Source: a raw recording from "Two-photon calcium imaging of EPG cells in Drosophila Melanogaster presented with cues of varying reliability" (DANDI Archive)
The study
The authors image EPG neurons, the head-direction (compass) cells of the Drosophila central complex, in head-fixed flies walking on an air-supported ball. They ask how cue reliability shapes the head-direction signal and how cues are combined and learned.

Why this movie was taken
It is one of many recordings, not chosen for what it shows. Adult female fly 62 (60D05/GCaMP7f) sees a bright stripe rotating in open loop, independent of her turns; stripe speed, direction and position are not in the file. GCaMP7f brightens with calcium, a proxy for activity. The protocerebral bridge runs across the frame; each half maps the full circle of directions. Top: fluorescence, mean of 12 planes. Bottom: rise above each pixel's 20th percentile in the clip. 138 frames, 0 to 29.88 s, about 0.22 s apart, two volumes averaged per frame; scale not recorded. Heading on the ball, listed to 27 s, stays between about -30 and -97 degrees from 1 to 11 s, then runs steadily to -868. Averaging planes hides depth. In-plane motion was corrected (up to 8.8 raw pixels); leftover movement can show in the bottom panel. Bleaching was not corrected; the view may be rotated or mirrored.

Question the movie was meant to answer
How does EPG activity along the bridge behave over time while the stripe rotates independently of the fly's own turning?

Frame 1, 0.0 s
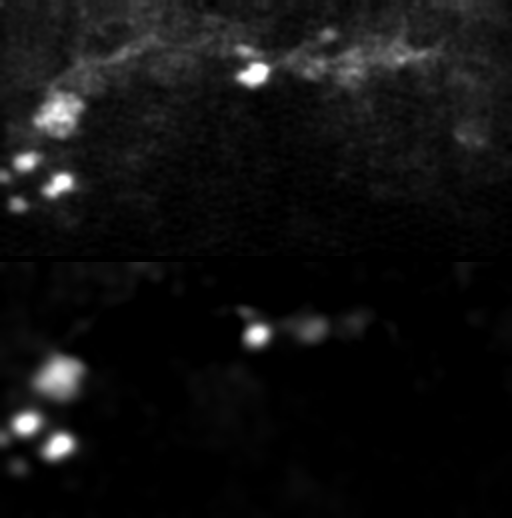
The EPG neurons form the fly's compass: their dendrites tile the ellipsoid body as a ring, and their axons project to the protocerebral bridge, which arches across this view. From other work, local excitation and broad inhibition hold activity in a single bump on the ring. The bridge carries that bump as two copies, one per half, which shift together along the glomeruli as heading changes. Visual input through ring neurons anchors the bump, while self-motion signals from the fly's turns push it. Here the stripe turns regardless of her steering, so the two cues can disagree; without the stripe's position, heading on the ball is the only comparison.

At the start, the EPG population already holds a localized pattern. GCaMP7f is high above its own low level in the outermost glomerulus of one half, and more weakly just past the midline in the other, while most of the bridge stays quiet. An outer end paired with the opposite inner end is what two copies of one heading should give, since these glomeruli serve neighbouring directions. The compact midline spot may belong to that bump. The small round spots below the outer end are probably EPG cell bodies, also calcium-rich, though averaged depth leaves this uncertain.

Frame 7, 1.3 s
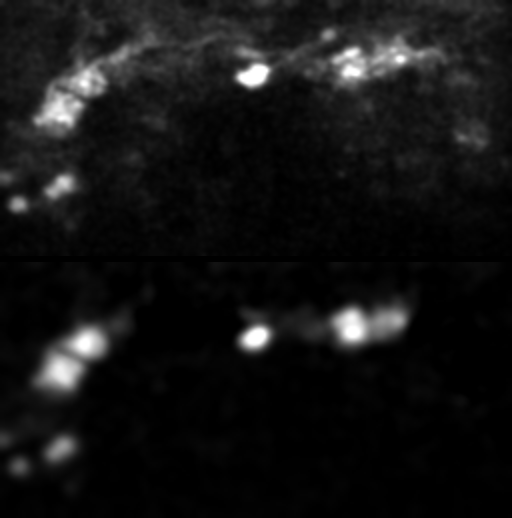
The EPG bump is moving around the ring, and both of its bridge copies shift the same way along the arch. In one half, activity spreads from the outermost glomerulus to its inner neighbour, which matches it by 1.3 s. In the other half, the glomerulus just past the midline fades while those farther out rise. This matched shift supports two copies of one heading. It comes in steps: a jump by about 0.4 s, a near-hold to 1.1 s, then a second step. Probably excitation recruits neighbouring EPG cells as inhibition quiets those left behind. Her listed heading changes by 76 degrees in the first second, roughly twice the bump's shift so far, so a turn or stripe motion could drive it; this interval cannot separate them.

The midline spot stays bright throughout, as does the outermost glomerulus, so it may still belong to the same group of cells. One presumed cell body vanishes by 0.2 s, faster than GCaMP7f usually decays, so a shift in depth may contribute to the first jump, but less plausibly to the later step.

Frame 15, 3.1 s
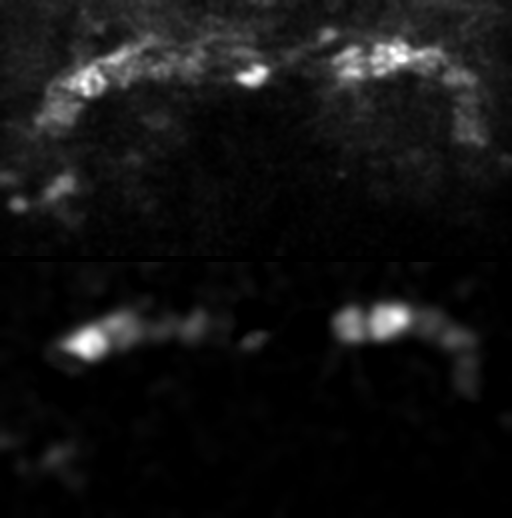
The EPG bump creeps on in the same direction, then its activity spreads around the ring. In one half the outermost glomerulus dims by 2.0 s, holds to 2.8 s and drops out by 3.1 s, leaving its inner neighbour as the peak while the next one in rises. In the other half the peak moves one glomerulus outward. The shift is about one glomerulus, roughly 45 degrees in known EPG maps. Her listed heading reverses by about 48 degrees between 2 and 3 s while the bump only advances, so self-motion alone is an awkward explanation and the stripe a more likely one.

At 3.1 s weaker calcium also appears well ahead of the peak, at matching places in both halves. A fainter version flickered at 2.2 s. Probably inhibition has loosened, or a competing input is exciting EPG cells for a different direction, but one frame cannot show whether this will last.

The midline spot fades with the trailing edge and the presumed cell bodies, which fits tuning to the direction the bump is leaving.

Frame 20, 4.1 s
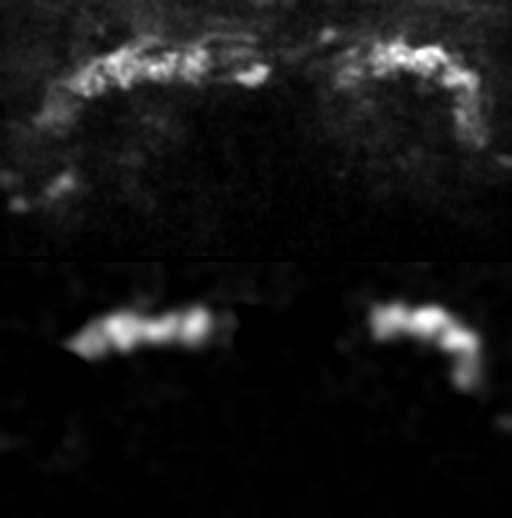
The EPG network is moving its heading estimate by recruiting cells well ahead of the bump, then filling the gap between them. The weak activity seen ahead at 3.1 s was the start of this. From 3.5 s it grows in both halves, and by 3.7 s it rivals the fading old peak, with a dimmer glomerulus between. Between 3.9 and 4.1 s that intermediate glomerulus rises, leaving a broad bump about four glomeruli wide in each half.

Meanwhile the trailing cells fall quiet: in one half the second glomerulus from the midline drops out at 3.5 s, while in the other the old peak declines gradually. This argues against a general loss of inhibition and favours a competing input, perhaps the stripe, pulling on a bump still held in place. Local excitation probably joins the two hills. Slow GCaMP7f decay could prolong the old peak, but cannot explain why cells farther ahead brightened first. Listed heading changes by only about 13 degrees between 3 and 4 s while the bump gains more than a glomerulus, so a turn is unlikely to be the main cause.

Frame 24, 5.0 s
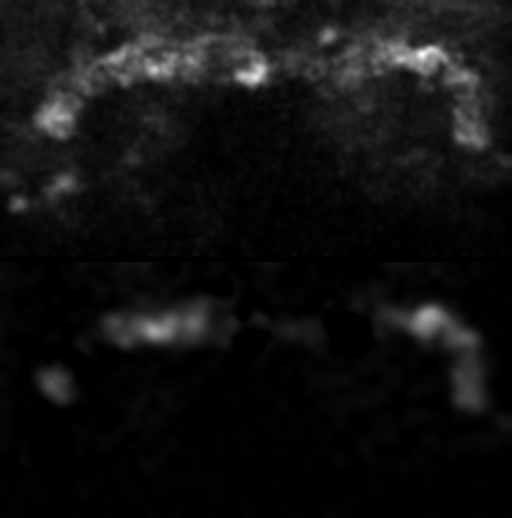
The EPG network first merges its two hills into one, then weakens while distant cells become active. From 4.1 to 4.8 s the once-dim intermediate glomerulus becomes the peak in one half, as trailing cells fade strongly and the cell group ahead declines modestly. In the other half, cells nearer the midline also fade, leaving a peak midway along the arm. This supports local excitation joining the hills, with competition probably narrowing the result to an intermediate direction.

By 5.0 s the merged bump has dimmed in both halves. The outermost glomerulus of one half, barely detectable at 4.8 s, rises clearly, with only faint activity just past the midline in the other half. These places match in direction, so a second hill may be forming. Activity has also grown toward the other outer end, which neighbours that direction across the ring's wrap, so continued forward spread is possible. A depth shift could exaggerate the rapid dimming, but not easily the selective rise. What drives the change remains unclear.

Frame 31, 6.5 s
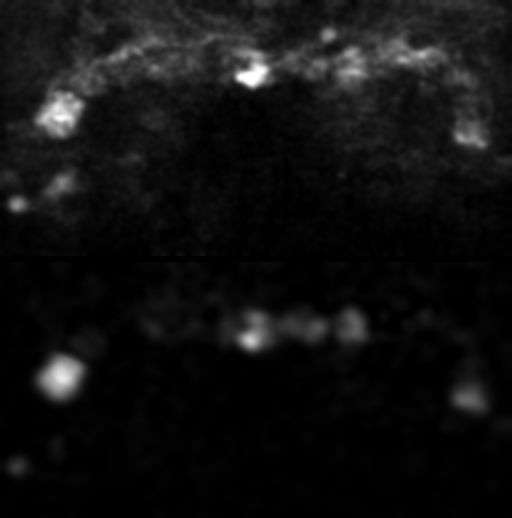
The EPG bump completes its passage around the ring, with activity handed across the wrap of the bridge in both halves. From 5.0 to 5.7 s the mid-arm cells fade, while the far outer end brightens and peaks around 5.5 s. By 6.1 s that end dims and the opposite outermost glomerulus strengthens, becoming the strongest site by 6.5 s. Meanwhile cells at and just past the midline rise, and the next glomerulus outward joins them at 6.5 s. The second hill seen at 5.0 s was therefore probably the bump's leading edge, although activity is weak and broad during the crossing.

The pattern is back near its starting place, almost a full circle, yet listed heading stays within about 67 degrees from 1 s onward, so her turns alone cannot explain this. The stripe is the likely driver, although internal drift is not excluded.

The midline spot and a presumed cell body also brighten again over about a second, supporting tuning to these directions.

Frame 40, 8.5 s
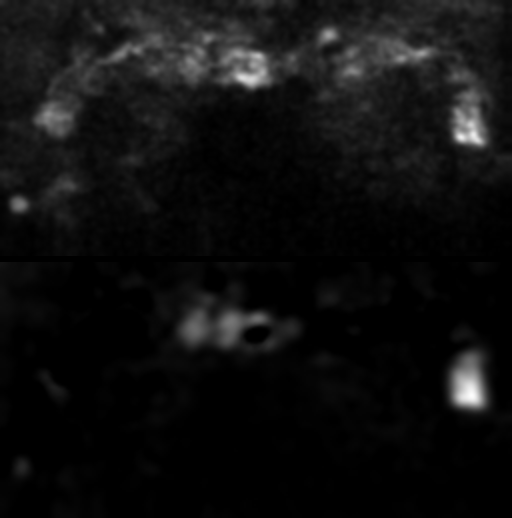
The EPG bump reverses, stepping back across the ring's wrap toward the directions it had just left. It nearly holds until 7.0 s; then, by 7.4 s, calcium falls in the glomeruli outward of the midline in one half, while activity gathers nearer the midline. By 7.9 s that half's outermost glomerulus has strengthened and its counterpart in the other half has faded sharply. The far end then grows strongest as two glomeruli just across the midline brighten, giving matching copies at 8.5 s.

Probably new excitation recruits EPG cells behind the bump while inhibition silences the old group. The backstep is large, more than 100 degrees, and most of it is over by 8 s, whereas listed heading changes by only about 7 degrees between 7 and 8 s and swings by 60 only afterwards. A turn is therefore an unlikely main cause. A stripe turning steadily one way would not by itself predict a reversal, so internal drift, or a contest between cues, remains possible.

The midline spot drops to its low level between 7.4 and 7.9 s; a depth shift may exaggerate this, but hardly explains the sustained opposite changes at the two ends.

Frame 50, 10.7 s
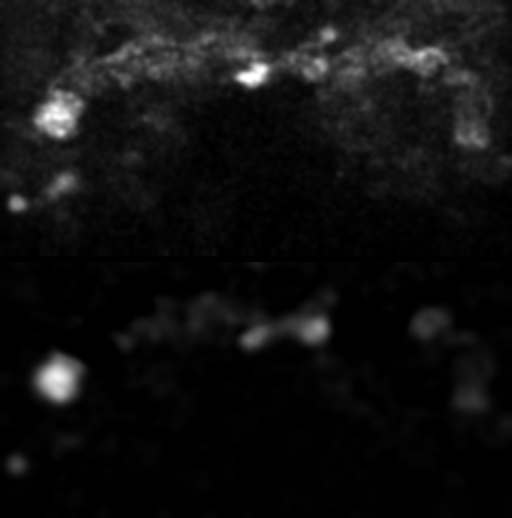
The EPG network first continues its backward step, then transfers its heading estimate abruptly to a distant direction. From 8.5 to 9.2 s, calcium shifts one glomerulus outward in one half, while activity at the opposite outer end extends inward, giving a matched move. Between 9.2 and 9.6 s a separate spot of activity flares at matching places in both halves, one glomerulus in from the first outer end and third from the midline in the other, and dies away.

Between 9.6 and 10.0 s the first half's outermost glomerulus lights up, with matching cells just past the midline, as both old peaks fade. By 10.3 s weak activity in cells farther along the arms forms a low, broad hill that coexists with the new one, then shrinks. Some of these cells brightened after 9.2 s, so slow GCaMP7f decay is not the whole cause.

A competing input has probably seized the bump. The jump spans roughly three glomeruli by the shorter route, more than her listed turn range, favouring the stripe or internal instability; its direction around the ring is unresolved. The midline spot brightens clearly only by 10.7 s, after the outermost glomerulus, which still fits shared tuning.

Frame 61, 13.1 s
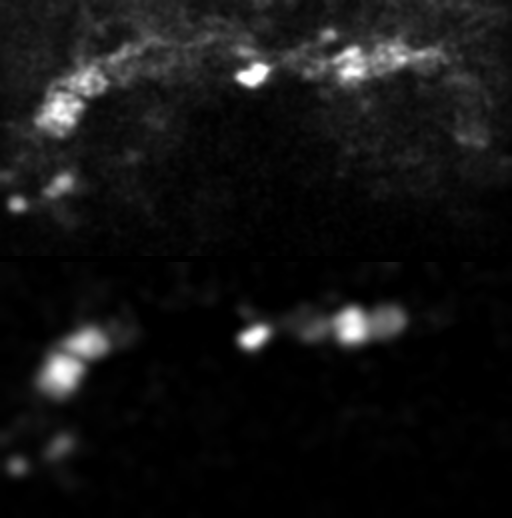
The EPG network settles the contest, then moves its bump forward again, in the direction of the opening seconds. By 11.1 s the remnant hill is almost gone, probably suppressed by inhibition from the winning cells. The bump then advances in steps that alternate between the halves. In one, the second glomerulus from the midline takes over as peak by 11.6 s, nearly holds to 12.2 s, and is joined by the third by 13.1 s. In the other, the outermost glomerulus stays strongest while its inner neighbour becomes clearly active only from 12.6 s. Known EPG anatomy could explain this stagger: the two halves sample interleaved ring wedges, offset by about half a glomerulus.

The net shift is roughly one glomerulus, about 45 degrees. It begins around when her steady turning starts, and she turns about 80 degrees over the same stretch. Self-motion is now a plausible driver, but the bump gains only part of that turn, so the stripe may be opposing it.

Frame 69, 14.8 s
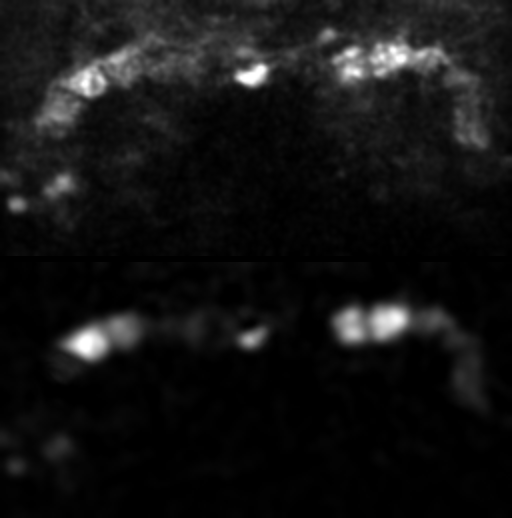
The EPG network resists a takeover, then carries its bump forward. The bump edges ahead to 13.7 s, when the inner neighbour outshines the outermost glomerulus in one half. From 13.7 to 14.2 s a rival hill grows at the opposite outer end and just beside the midline in the first half, matching places behind the bump across the wrap. As it grows, calcium falls in the old group in both halves, and the first half's balance slips back toward its outermost glomerulus. Shared inhibition probably weakens the bump while a competing input, perhaps the stripe, excites the rival.

By 14.6 s the rival fades and the bump recovers. By 14.8 s the outermost glomerulus is nearly quiet, and the peak in the other half reaches the third glomerulus. Faint activity now also reaches ahead along both arms.

The net shift of about one glomerulus follows the direction I tied to her turning and, with about 35 degrees of listed turn, is no smaller than self-motion would predict. The detour to the rival is not explained by that turn. The matched rise and fall make a depth shift an unlikely explanation.

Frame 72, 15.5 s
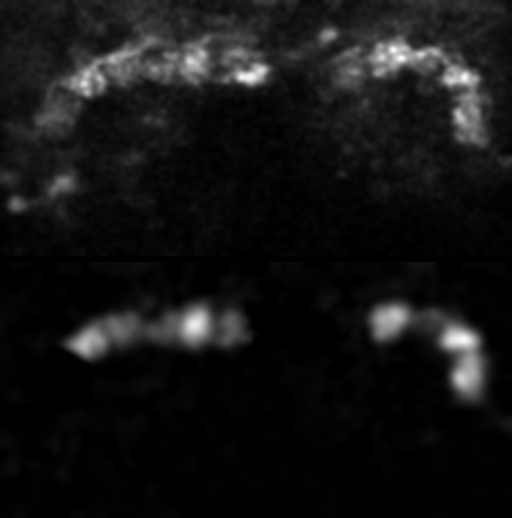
The EPG network is again recruiting cells well ahead of the bump rather than sliding it smoothly forward. The faint activity noted ahead at 14.8 s was the start: by 15.0 s a second hill is clear in both halves, and by 15.5 s it outshines the old peak, about two to three glomeruli ahead. The glomeruli between stay dimmer, so the two hills have not merged.

The old group shrinks from behind. In one half, the second glomerulus from the midline falls sharply by 15.0 s and is quiet by 15.5 s, while the third stays bright until 15.3 s and then dims. Because its neighbour fades so quickly, slow GCaMP7f decay alone probably does not explain the third's persistence; local excitation may still hold it as shared inhibition grows.

Her average turning predicts only about 35 degrees, too little for this leap. A competing input, perhaps the stripe, is likely, although internal instability remains possible. The pattern closely resembles that at 3.7 s.

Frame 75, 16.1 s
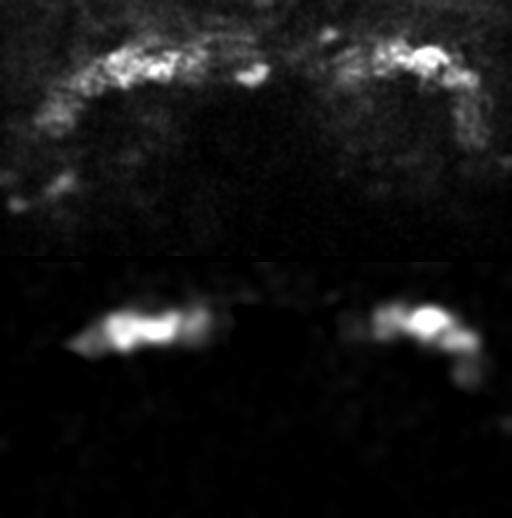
The EPG network resolves the two hills by merging them onto a direction between them, not by letting the leading hill win. At 15.7 s the dim glomeruli between the hills brighten in both halves while both flanks remain active. By 15.9 s these middle cells are the peak, and by 16.1 s they outshine either earlier hill as calcium falls behind and ahead alike. Local excitation from both sides probably converges on the cells between, and shared inhibition then trims the flanks. Slow GCaMP7f decay may prolong the flanks but cannot make the middle rise, and opposite changes in neighbouring glomeruli argue against a depth shift.

This repeats the merger near 4 s at nearly the same pace, stage for stage about 11.8 s later, which points to a regularly returning input. So the hill at 15.5 s was not a completed leap. Since 14.8 s the main peak has advanced one to one and a half glomeruli, while she turned about 75 degrees. Self-motion could therefore account for the net step, though not easily for the detour through a distant second hill, where the stripe is the better candidate.

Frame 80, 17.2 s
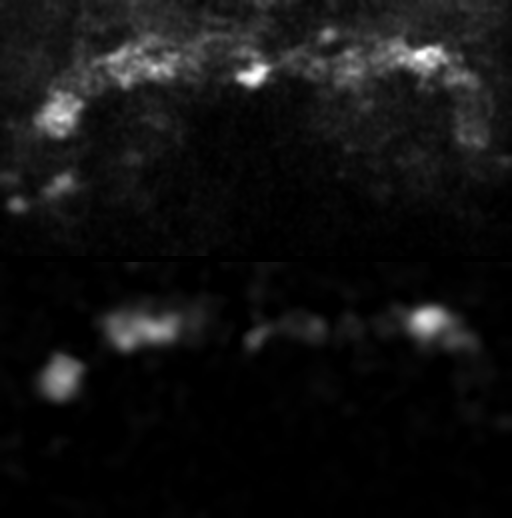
The EPG network holds its merged bump, then begins another contest with a distant direction. Until 16.6 s the peaks stay in place and only trailing edges dim, a slight forward creep. Between 16.6 and 16.8 s the outermost glomerulus of one half lights up abruptly, with fainter matching activity just past the midline in the other. This second hill grows to 17.2 s while the old peaks fade gradually. The old peak still leads in one half, so the transfer is incomplete.

The cells between stay dim, or fall quiet in the first half, arguing against the bump sliding there. The new hill lies about three glomeruli behind by the shorter route, whereas she turns about 80 degrees in the forward direction, nearly two glomeruli. A competing input, probably the stripe, may be recruiting these cells while shared inhibition weakens the old group; internal instability could do the same. The site resembles 5.0 s, but here the far outer end fades rather than strengthens, so a forward passage is not yet supported. The midline spot brightens with the hill, again fitting shared tuning.

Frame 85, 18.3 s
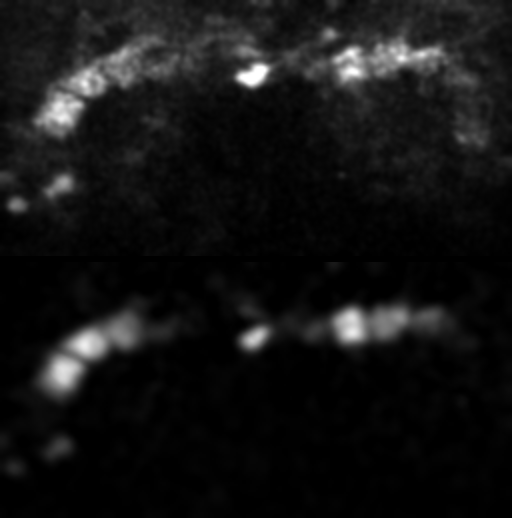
The EPG network lets the contest run slowly, then abruptly settles on directions between the two hills. From 17.2 to 17.9 s the old mid-arm peaks dim in both halves, while the rival strengthens at the outermost glomerulus of one half and weakly near the midline in the other. Between 17.9 and 18.1 s the intermediate cells ignite: the second glomerulus from the midline jumps from near quiet, and the outermost glomerulus's inner neighbour rises with it. By 18.3 s these grow further as both flanks dim in the midline-side copy.

Local excitation from both hills probably recruits these cells, as in the earlier mergers, though the winning rival could simply have stepped forward by about what her turning predicts since 17.2 s. Since 16.6 s, however, the bump has moved about two glomeruli backward, opposite to the direction I tied to her turning. That favours the stripe or internal instability overriding self-motion. The midline spot and presumed cell bodies brighten too, but already before the jump, so a depth shift hardly explains it.

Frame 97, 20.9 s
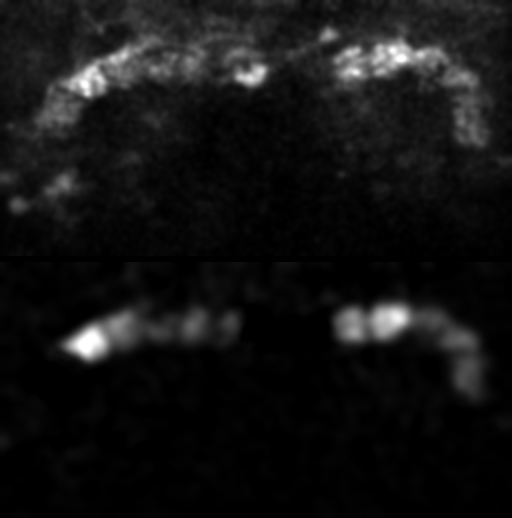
The EPG bump hesitates, advances about one glomerulus, then begins recruiting cells farther ahead. By 18.8 s its leading edge retreats, leaving the outermost glomerulus of one half as the peak. Weak activity also flickers just behind the bump, at the opposite outer end and beside the midline, but disappears by 19.6 s.

The leading cells refill at 19.6 s. The inner neighbour takes over by 20.1 s and the outermost glomerulus falls nearly to its low level by 20.5 s; in the other half, the third glomerulus from the midline overtakes the second. Probably excitation passes to leading cells while inhibition quiets trailing ones. The midline spot and presumed cell bodies fade with the trailing edge.

The move follows her turning, but she turns roughly 100 degrees here, about twice what the bump travels, so the stripe or internal stability may oppose self-motion. By 20.9 s a weak second hill stands two to three glomeruli ahead in both halves, with dimmer cells between, resembling the start of the 15 s contest; its outcome is open.

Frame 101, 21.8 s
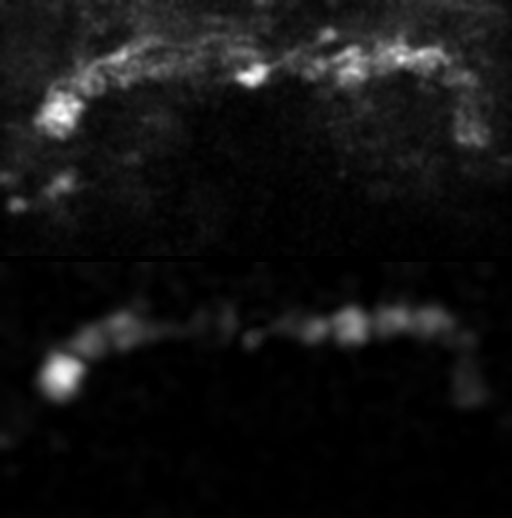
The EPG bump slips back about one glomerulus, while the hill noted ahead at 20.9 s fails to take over. In one half, the nearly quiet outermost glomerulus reappears by 21.2 s, equals or passes its inner neighbour by 21.6 s, and clearly dominates by 21.8 s. In the other, the peak returns from the third glomerulus to the second, and cells just past the midline join by 21.8 s. This gradual handover between neighbours suggests local excitation recruiting trailing cells while shared inhibition quiets the old peak.

The weak hill lingers until 21.6 s, then fades in both halves. Because the ring wraps, its far edge also approaches the bump from behind, so it may have helped pull the bump backward. A fainter shoulder now appears ahead at matching places.

Her average turning predicts about 40 degrees forward, so the stripe or internal instability probably overrode self-motion. The midline spot's late brightening again fits shared tuning; matched shifts in both halves argue against depth movement.

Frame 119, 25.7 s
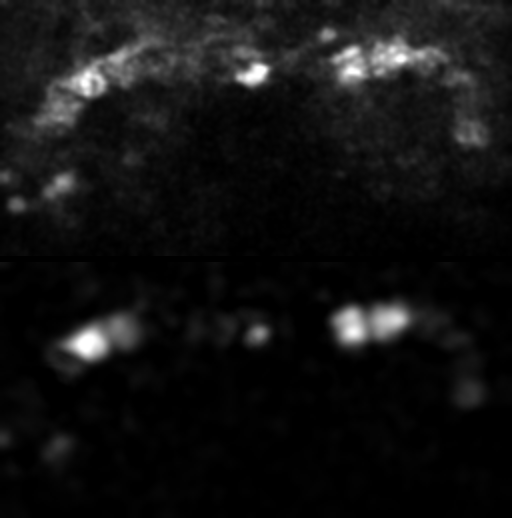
The EPG network rejects a distant competing direction, shrinks to a tight bump, then advances it by neighbour recruitment. The shoulder noted at 21.8 s grows into a second hill that peaks at 22.2 s, two to three glomeruli ahead in both halves, and briefly outshines the main bump's midline-side copy, which slips inward. By 22.7 s the hill has collapsed, leaving the outermost glomerulus of one half and cells just past the midline in the other. Probably the established bump wins through shared inhibition. The same middle cells also rose near 4.6, 10.3 and 16.4 s, so this input returns about every 6 s, as a steadily turning stripe would.

The forward handover is gradual. By 23.8 s the second glomerulus from the midline leads in its half; the outermost glomerulus's inner neighbour rises by 24.4 s, overtakes it by 25.1 s and leaves it nearly quiet by 25.7 s. The midline spot and presumed cell bodies peak with the trailing cells and fade with them.

She turns about 240 degrees after 21.8 s, yet the bump gains only about one glomerulus. Self-motion may set the direction, but the stripe or internal stability probably holds the bump back.

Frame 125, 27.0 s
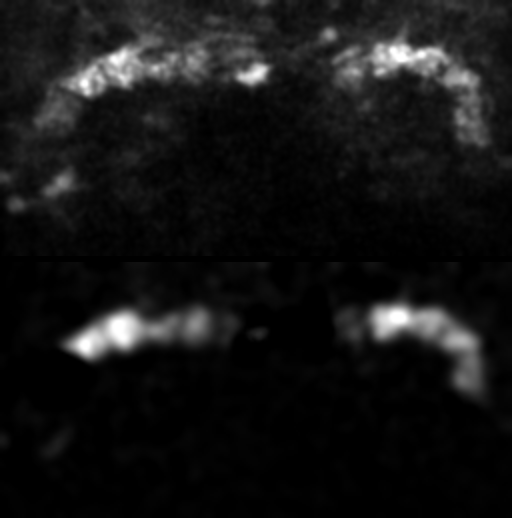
The EPG bump slips briefly backward, then joins up with a second hill that forms ahead of it. By 26.2 s the outermost glomerulus, nearly quiet at 25.7 s, has refilled in one half, and the peak in the other returns to the second glomerulus from the midline. By 26.4 s these trailing cells weaken as calcium rises ahead in both halves, strongest at the far outer end by 26.6 s.

Between 26.6 and 27.0 s the dim intermediate cells fill in, while the forward hill's far flank fades and trailing cells fall quiet. The peak now lies about one glomerulus ahead of 25.7 s, with a broad leading shoulder. Local excitation probably bridges the hills, as near 4 and 16 s, though here the merger is incomplete.

She turns about 75 degrees, so self-motion could explain the net advance, but not readily the backslip or distant recruitment. Opposite changes along each arm argue against a depth shift as the whole cause.

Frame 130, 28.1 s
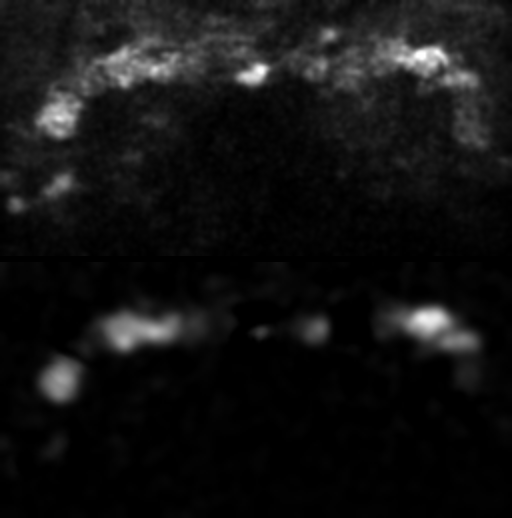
The EPG network completes the merger left unfinished at 27.0 s, then opens another contest with a distant direction. The pattern holds to 27.3 s. Then the trailing inner neighbour of the outermost glomerulus dims, while the dim cells between the hills brighten and the forward flank fades. In the other half the peak steps outward and the far outer end fades too. The bump thus narrows about one glomerulus ahead, probably as local excitation fills the gap and shared inhibition trims both flanks.

From 27.5 s a second hill appears at the outermost glomerulus of one half and beside the midline in the other, matching places two to three glomeruli behind. It stalls to 27.9 s, then strengthens by 28.1 s as the old peak weakens in the first half. Cells between stay dim, suggesting distant recruitment rather than sliding, as at 16.8 s. The old peak still leads in the other half. Heading is not listed after 27 s, but the middle cells peak again near 27.7 s, in step with their roughly 6-second recurrence, which favours the stripe over internal instability.

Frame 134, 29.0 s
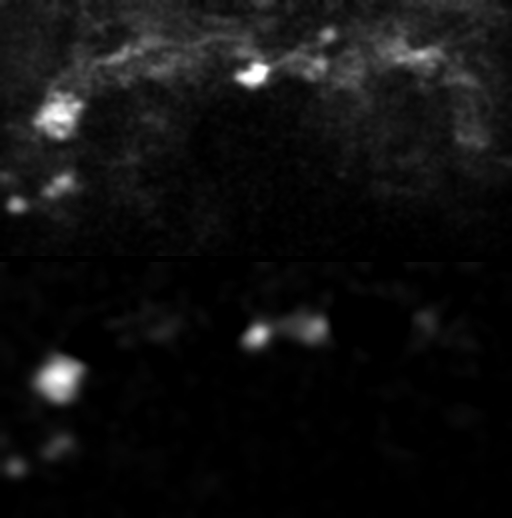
The EPG network completes the takeover: the hill that formed behind the bump wins outright, and its heading estimate jumps without passing through the cells between. From 28.1 to 28.6 s the outermost glomerulus of one half strengthens while the old mid-arm groups fade in both halves; by 29.0 s they are nearly at their low level. They dim in place, and the outermost glomerulus's inner neighbour stays quiet, so the bump neither slides nor merges as it did near 4 and 16 s. This resembles the transfer near 10 s.

The winning cells probably silence the old group through shared inhibition, and its smooth, second-long fade may be mostly GCaMP7f decay after firing has already fallen. In the other half, the matching activity beside the midline gains only modestly, spreading inward.

The midline spot and presumed cell bodies brighten steadily with the winner, again fitting shared tuning; this gradual rise makes an abrupt depth shift unlikely. Without listed heading, the competing input remains unidentified.

